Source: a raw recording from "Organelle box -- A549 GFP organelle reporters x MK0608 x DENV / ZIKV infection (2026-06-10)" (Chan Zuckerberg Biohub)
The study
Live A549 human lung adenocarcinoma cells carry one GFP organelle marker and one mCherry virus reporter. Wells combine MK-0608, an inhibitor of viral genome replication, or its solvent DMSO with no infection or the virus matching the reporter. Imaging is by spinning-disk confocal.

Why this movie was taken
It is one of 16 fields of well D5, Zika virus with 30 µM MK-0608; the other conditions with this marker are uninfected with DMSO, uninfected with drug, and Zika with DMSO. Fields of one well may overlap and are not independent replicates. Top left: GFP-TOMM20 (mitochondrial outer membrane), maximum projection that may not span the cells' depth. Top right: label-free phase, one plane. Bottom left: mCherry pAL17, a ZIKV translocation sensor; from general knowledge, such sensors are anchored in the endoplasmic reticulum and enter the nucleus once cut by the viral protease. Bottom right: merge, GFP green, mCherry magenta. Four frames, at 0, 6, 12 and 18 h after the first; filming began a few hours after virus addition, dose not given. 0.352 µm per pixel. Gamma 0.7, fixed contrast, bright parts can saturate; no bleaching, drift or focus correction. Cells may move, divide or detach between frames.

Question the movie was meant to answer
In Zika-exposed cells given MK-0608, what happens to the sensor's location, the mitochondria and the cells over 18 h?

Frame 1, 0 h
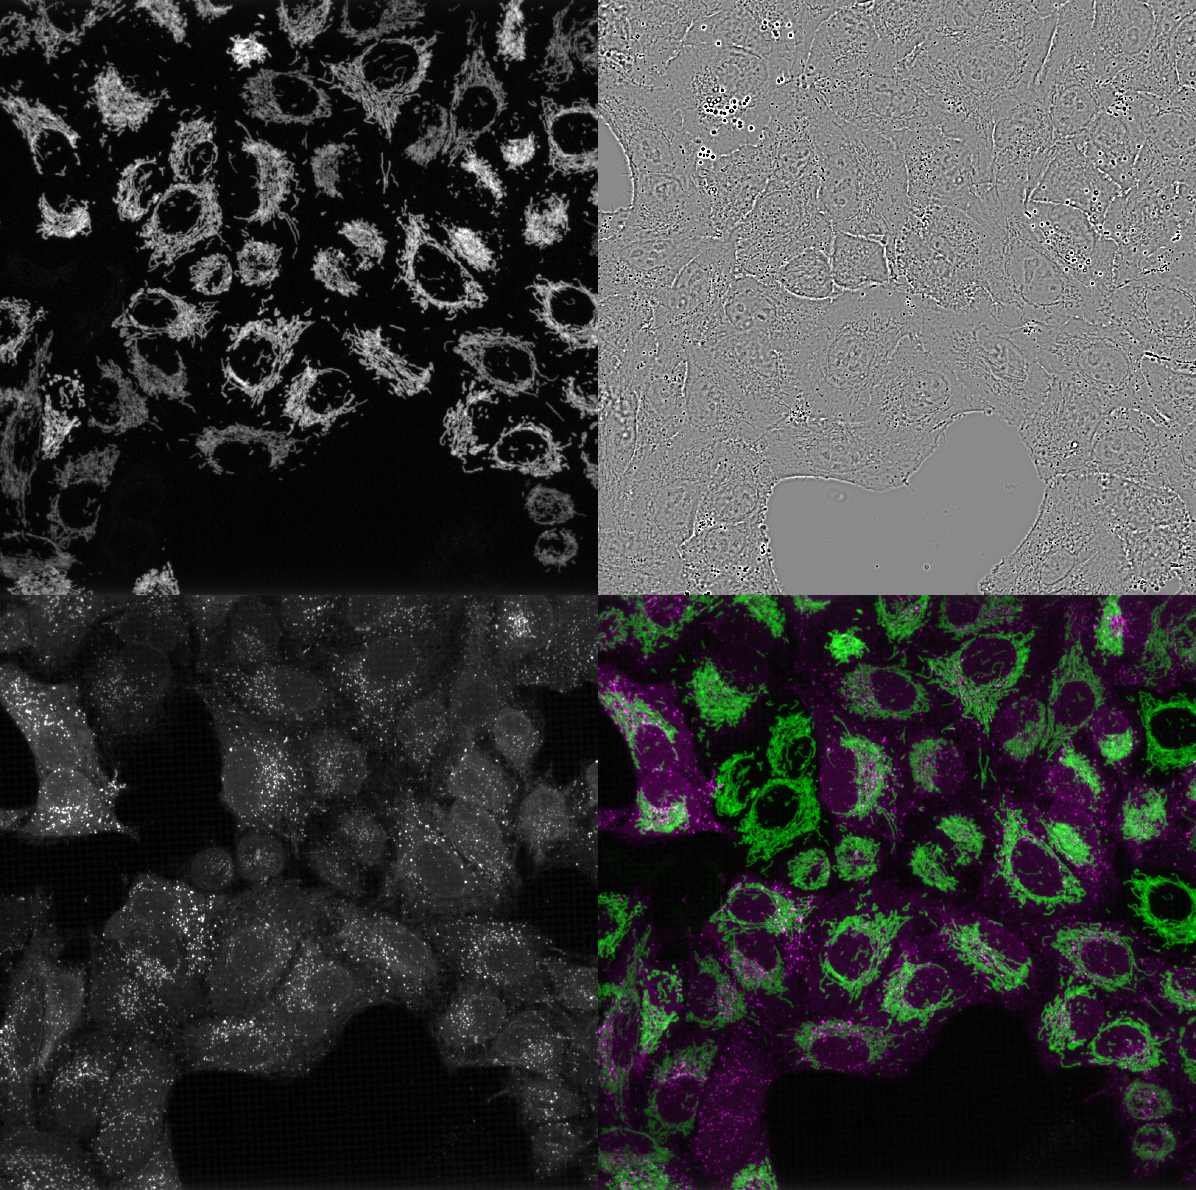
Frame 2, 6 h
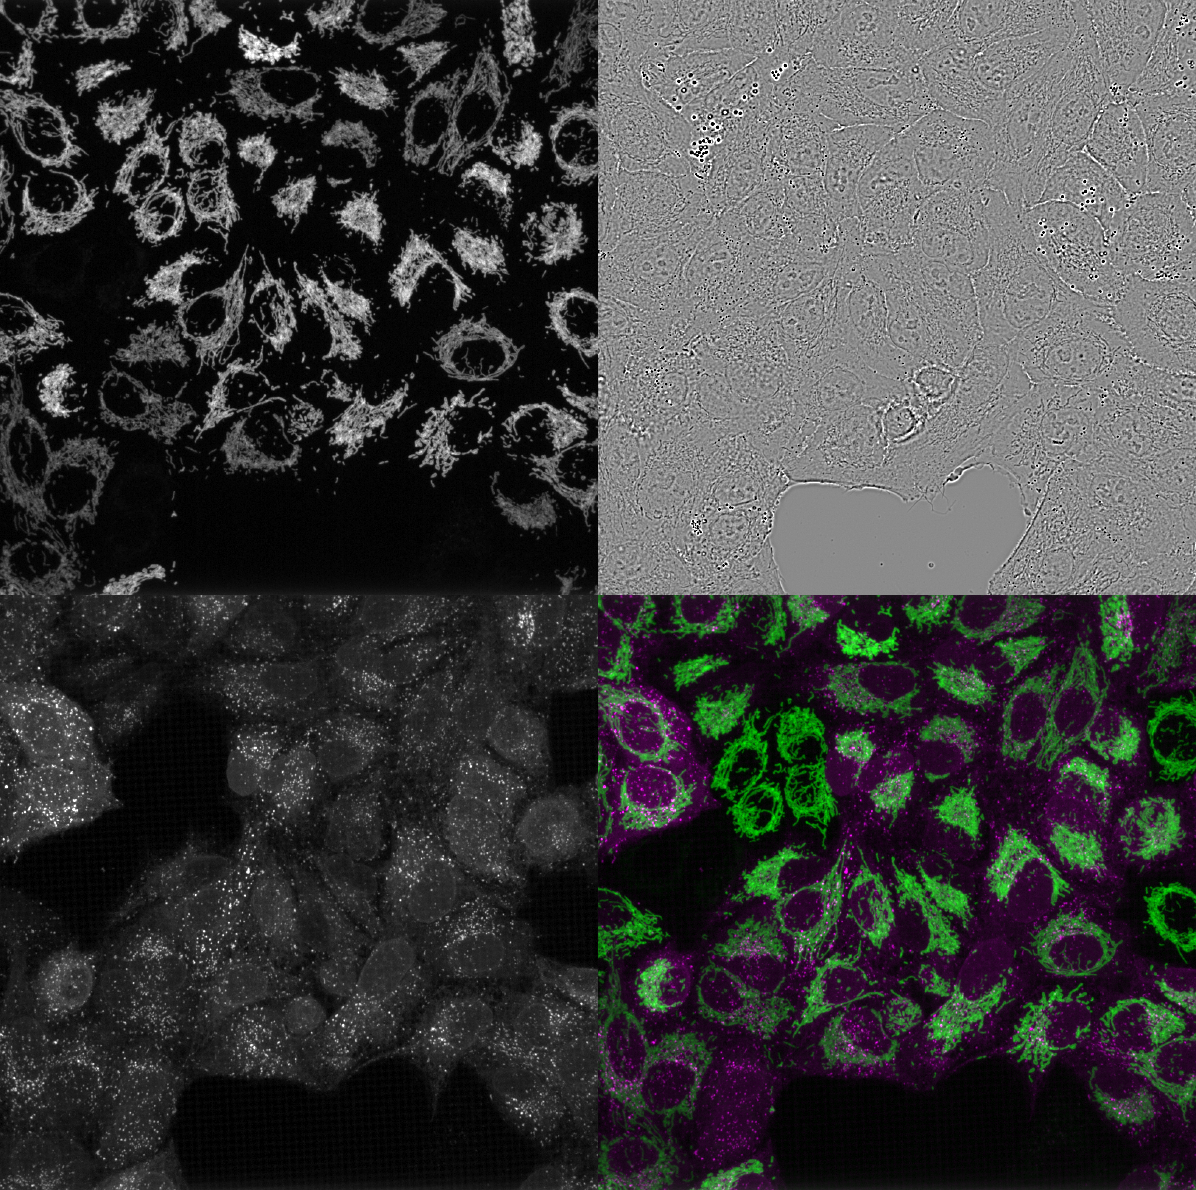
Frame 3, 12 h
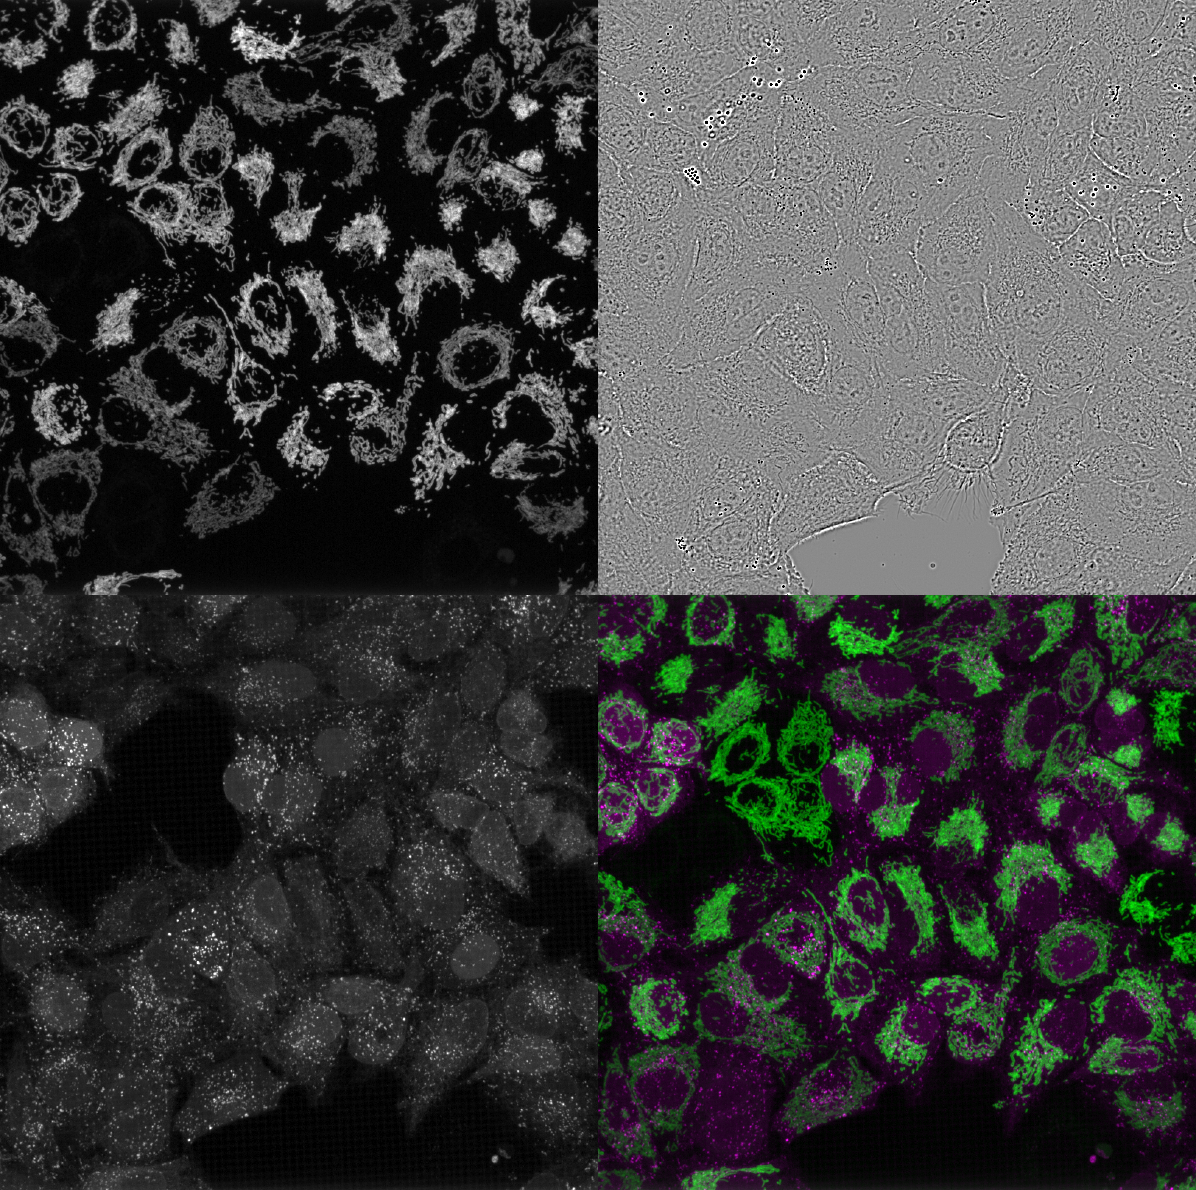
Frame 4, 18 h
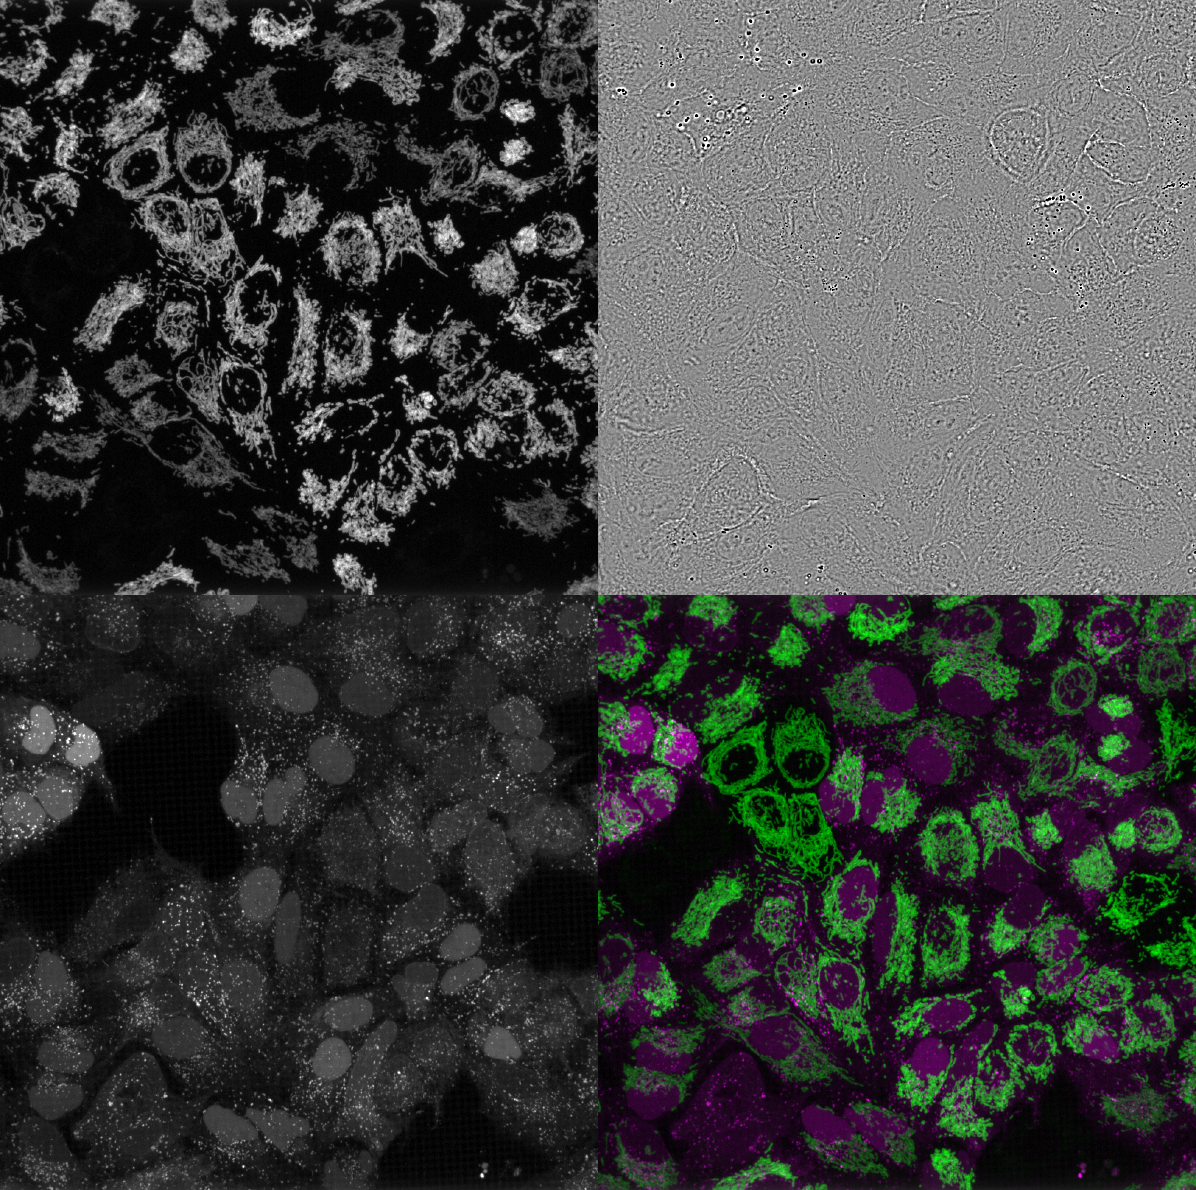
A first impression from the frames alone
The Zika protease sensor moves to nuclei late despite 30 µM MK-0608. Seen: mCherry is mainly cytoplasmic at 0 h, modestly nuclear in some cells at 12 h, and in sharp-edged ovals in many cells at 18 h, at least ten of them about three or more times brighter than their surroundings. The notes report no such nuclei in uninfected fields, and similar nuclei about twelve hours earlier in Zika with solvent. Known: the polymerase inhibitor should stop amplification but not translation of incoming genomes. Inference: protease builds up slowly, from residual replication, from long-lived incoming genomes, or because the active drug declines in the cells. These have different consequences for what the sensor measures.

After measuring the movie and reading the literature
Antiviral delays, but does not stop, Zika sensor
In one well of Zika-exposed cells given the replication inhibitor MK-0608, the protease sensor stayed out of most nuclei for about 12 hours and then stood out in 21 of 54 nuclei at 18 hours in the main field, against 0 of 42 in an uninfected drug-treated field, which looks like a delay of about 10-12 hours; its cause was not tested.

What cannot be tested comes first: the cause. There are no viral RNA data, dose series, drug re-addition or replicate wells, so this report establishes an event and its association with virus, not a mechanism. The delay compares one drug-treated well with one field of one untreated well.

The sensor is expected, from general knowledge, to be tethered in the cytoplasm until the Zika protease cuts it, after which its fluorescent part enters the nucleus. In the main field mCherry is diffuse and punctate at 0 and 6 h, a few nuclei stand out at 12 h, and many smooth, sharp-edged nuclei are present at 18 h. Of 54 hand-placed nuclei at 18 h, 21 are at least twice as bright as cytoplasm and 9 at least threefold; in an uninfected drug-treated field it is 0 of 42. A closer cytoplasmic ring gives 14 and 4 of 54, still 0 of 42. Scoring was unblinded, but a strict automatic count agrees: 0, 0, 0, 6 over time in main, 12 and 9 at 18 h in two more fields of the well, and 0 in 12 uninfected field-frames. Positions followed by hand stay near 0.8-1.0 until 6 h and reach 1.6-5.4 at 18 h.

Without drug the same change comes earlier: 17 of 45 nuclei at 6 h, and strict counts of 0, 3, 17, 23. Drug-treated cells at 18 h thus resemble untreated cells at about 6-8 h, a lag of about 10-12 h.

Could processing have made it? GFP is a projection and the mCherry depth handling is not stated, so overlap can blur ratios, and saturation and gamma compress them. But all conditions share processing, gamma was undone, saturation is at most 0.16% of pixels, and mean mCherry is steady. Six-hour gaps make cell links uncertain, not the population counts.

I favour residual replication. A cleaved, stable sensor should rise early and steadily under a constant protease pool; these cells are flat, then accelerate (inference). Potency fits: in Vero cells the compound's EC50 against Zika was 5.7-20 µM in three assays, and 22 µM cut viral RNA by 1.7 log10. The same paper saw antigen almost completely blocked at 11 µM, which speaks against an easy match. Fading drug, incoming genomes, or weaker infection of this well remain possible.

The record reports no results. The nearest paper opened, PMC4862633, covers partial suppression by this drug; PMC9640912 covers a related sensor, entering nuclei from about 8 h after dengue. What is left is the live timing of delayed entry in A549 cells: a useful demonstration, of modest interest.

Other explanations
1. Drug activity fades late, then replication resumes. For: flat then rising curve. Against: no direct evidence; four frames cannot separate it from slow growth. About 0.15.
2. Protease made from incoming genomes without replication. For: the drug does not block translation. Against: no measured rise at 0-6 h and acceleration at 12-18 h. About 0.10.
3. Later or weaker infection in well D5 than C5, unrelated to drug. For: one well each. Against: only that three D5 fields agree, which does not separate well from drug. This would remove the delay claim, not the translocation. About 0.10.
4. Drug, crowding, non-viral cleavage or death. Against: 0 of 42 nuclei at >=2 in an uninfected drug field, 0 strict hits in 12 uninfected field-frames. About 0.02.
5. Imaging artefact. See full report; about 0.01.

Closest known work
Nearest: PMC4862633 (opened), 7DMA, i.e. MK-0608, against Zika in Vero cells. Same: compound, virus species, dose-dependent partial suppression, delayed disease in mice; viral RNA production starts at 10-12 h. Differs: no live sensor, no A549, no single-cell timing; near-complete antigen block at 11 µM.
PMC9640912 (opened): FlavER, an ER-anchored protease sensor. Same: nuclear entry in infected and not mock cells; onset about 8 h, half-maximum about 14 h after dengue. Differs: U2OS, dengue time-lapse, no polymerase inhibitor in the passages read; it reports a linear nuclear rise.
PMC12336820 (opened): same sensor family, cleavage determinants, no drug timing.
PMC12057363, PMC12737359 (not opened; abstracts).
Left as new: only the live timing of delayed sensor entry in A549 under 30 µM MK-0608, in one well. Nine searches of open titles and abstracts found no report of it.

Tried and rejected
First detector outlined puncta clusters; replaced, then made strict. Positive control C_5_10 gave 0, 3, 17, 23, so the uninfected zeros are informative.
Went against or did not help: the looser detector scored up to 4 uninfected objects at >=2, and at 0 h one uninfected and two D5 objects at >=3 (contours suggest whole cells or puncta). The fixed-threshold area fraction (>25) did not separate conditions. The closer annulus cut main >=3 to 4 of 54. At 0 h one untreated C5 position ('upper', 2.37) was probably misplaced on bright cytoplasm, so that trace is not used; the other C5 trace rose from the first interval (0.68, 1.25, 2.15, 4.85).
Not done: blinded scoring, second Zika + DMSO field (C_5_8, open budget used), mitochondria, lineage or neighbour clustering.

